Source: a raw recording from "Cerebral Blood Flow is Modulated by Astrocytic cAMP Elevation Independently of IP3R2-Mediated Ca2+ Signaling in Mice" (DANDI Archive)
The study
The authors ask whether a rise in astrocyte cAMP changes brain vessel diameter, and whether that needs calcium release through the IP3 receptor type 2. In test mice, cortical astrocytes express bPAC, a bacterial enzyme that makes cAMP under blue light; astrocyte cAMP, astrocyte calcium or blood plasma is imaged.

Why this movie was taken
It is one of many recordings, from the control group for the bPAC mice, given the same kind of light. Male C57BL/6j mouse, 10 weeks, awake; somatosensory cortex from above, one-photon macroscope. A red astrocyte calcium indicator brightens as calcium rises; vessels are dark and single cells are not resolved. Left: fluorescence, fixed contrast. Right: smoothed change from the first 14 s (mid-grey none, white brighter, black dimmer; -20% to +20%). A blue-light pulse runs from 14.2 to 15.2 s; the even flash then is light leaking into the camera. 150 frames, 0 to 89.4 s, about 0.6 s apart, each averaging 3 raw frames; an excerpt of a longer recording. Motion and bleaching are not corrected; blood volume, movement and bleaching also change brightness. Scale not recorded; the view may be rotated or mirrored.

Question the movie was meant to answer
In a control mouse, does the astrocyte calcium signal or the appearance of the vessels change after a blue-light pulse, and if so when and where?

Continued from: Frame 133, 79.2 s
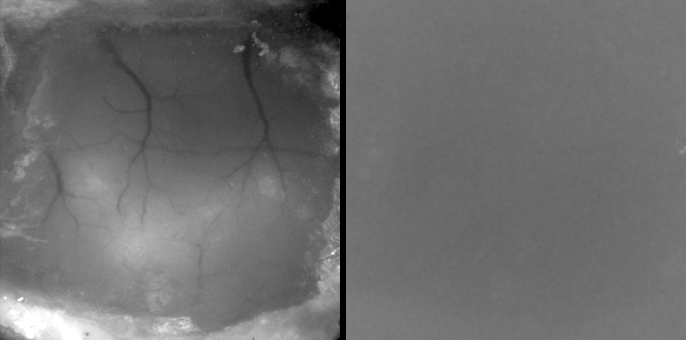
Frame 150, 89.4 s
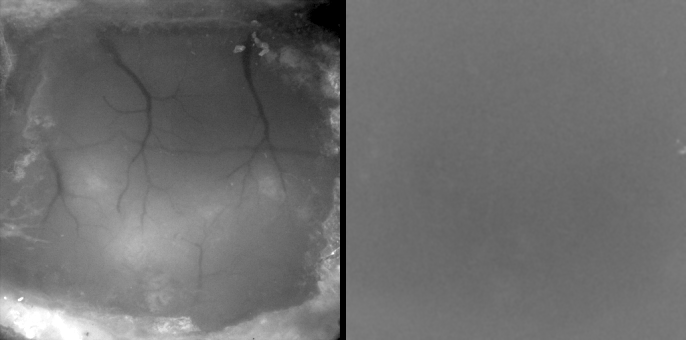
The astrocytes end the excerpt at rest, with no new calcium rise in the last 10 s. The pooled signal stays about 3% below reference, apart from a small, brief recovery around 85.8 s, when the upper cortex comes within about 2% and the upper central trunk turns faintly pale. Both reverse by 87.6 s, so this is baseline flicker, probably from blood volume.

The lower centre is now lowest, whereas the first dip was deepest in the upper cortex. Slow bleaching probably contributes: the same mouse under anaesthesia, with no transients, loses about 3% steadily over 90 s in another recording. Weaker dimming at the margins does not exclude this, as I implied earlier, because tissue without indicator could bleach less.

Overall, the largest apparent calcium transient followed the light by 1-2 s and ended within about 7 s, but rises 60-70% as large recurred without light, and three other awake control recordings lack such a rise within 7 s of the same pulse. Light-evoked arousal and coincidence remain hard to separate, with coincidence now the stronger rival. The vessels show no visible, sustained calibre change, though small dilations could be missed.

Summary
Astrocytes wrap cortical vessels and, in other work, release stored calcium through IP3 receptors when arousal delivers noradrenaline. Here the pooled astrocyte signal swung within about 2% of rest until the blue light. The flash at 14.4-15.0 s was mostly leak, and by 15.6 s the signal was only about 2% above reference. It then grew in the dark to 9-10% across much of the cortex by 18.0 s, and about 15% beside the small branching vessel. It fell from 19.2 s and crossed reference near 21.6 s, as expected if cells pump calcium back into stores. The cortex brightened together, within about one frame, which fits a widespread trigger; the upper cortex fell about half a second ahead of the lower.

Smaller rises without light peaked near 42 s (about 4%) and 60 s (about 5% in the upper cortex). Counted from the low level before each, they were about 60-70% as large as the first. A barely measurable shift of the whole view came early in each of these three rises, consistent with movement or arousal bouts. Between rises the signal returned to a level that sank slowly, from about 2% below reference before the light to about 4% below near 71 s. Absorbing blood and slow bleaching probably both contribute. Vessels kept their course and measurable calibre.

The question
Partly answered. The astrocyte signal did rise after the pulse, visibly from 15.6-16.2 s, peaking at 18.0-18.6 s and ending by about 21.6 s. It was broad and strongest beside the small branching vessel. Growth after the 15.6 s frame excludes leak as its main cause. Light is not shown to be the cause: rises recurred without it, and three other awake control recordings, one from this mouse, show no rise in the 7 s after the same pulse, although each had just had a spontaneous one. In the other recording from this mouse, a rise before the light had nearly the same spatial pattern. Spontaneous arousal that happened to follow the pulse is therefore at least as likely as startle.

The vessels showed only faint changes in contrast. The trunks turned pale at 15.6-16.8 s, about twice as strongly as before the pulse, and the upper central trunk stayed pale for most of the time to about 29 s; its middle darkened at 20-21 s. No segment showed a sustained width change beyond about 4%, which is near the measuring scatter, so small dilations could be missed. In other work, trains of blue light dilated surface arterioles in mice without light-sensitive proteins, with no astrocyte calcium rise (PMC5290324); no such dilation was visible here.

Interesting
1. All three rises favoured the cortex around the central trunk and beside the small branching vessel. The repeat of this pattern in another recording from this mouse makes it a stable property of the preparation: local responsiveness, indicator level or background. Confidence is high for the pattern and low for the cause. Test with pupil and movement tracking, repeated real and sham pulses, noradrenergic blockers and an expression map.

2. The central trunk tended to pale as tissue brightened and darken as it dimmed, and the thin crossing vessel followed it by about a second, already before the light (2.4-3.0 s) and again at 63.0-63.6 s. Focus or brain shifts would move both together, so blood may fill one before the other, perhaps an artery before a vein. Confidence is moderate for the order and low for vessel type. Test with labelled plasma and vessel identification.

3. Low points had similar depths despite unequal rises, and swings of about 4% occurred before the light (9.6 s) and late (75.6 s). Slow blood-volume swings may therefore shape the apparent calcium signal. Confidence is moderate. Test with simultaneous haemoglobin reflectance and a calcium-insensitive fluorophore.

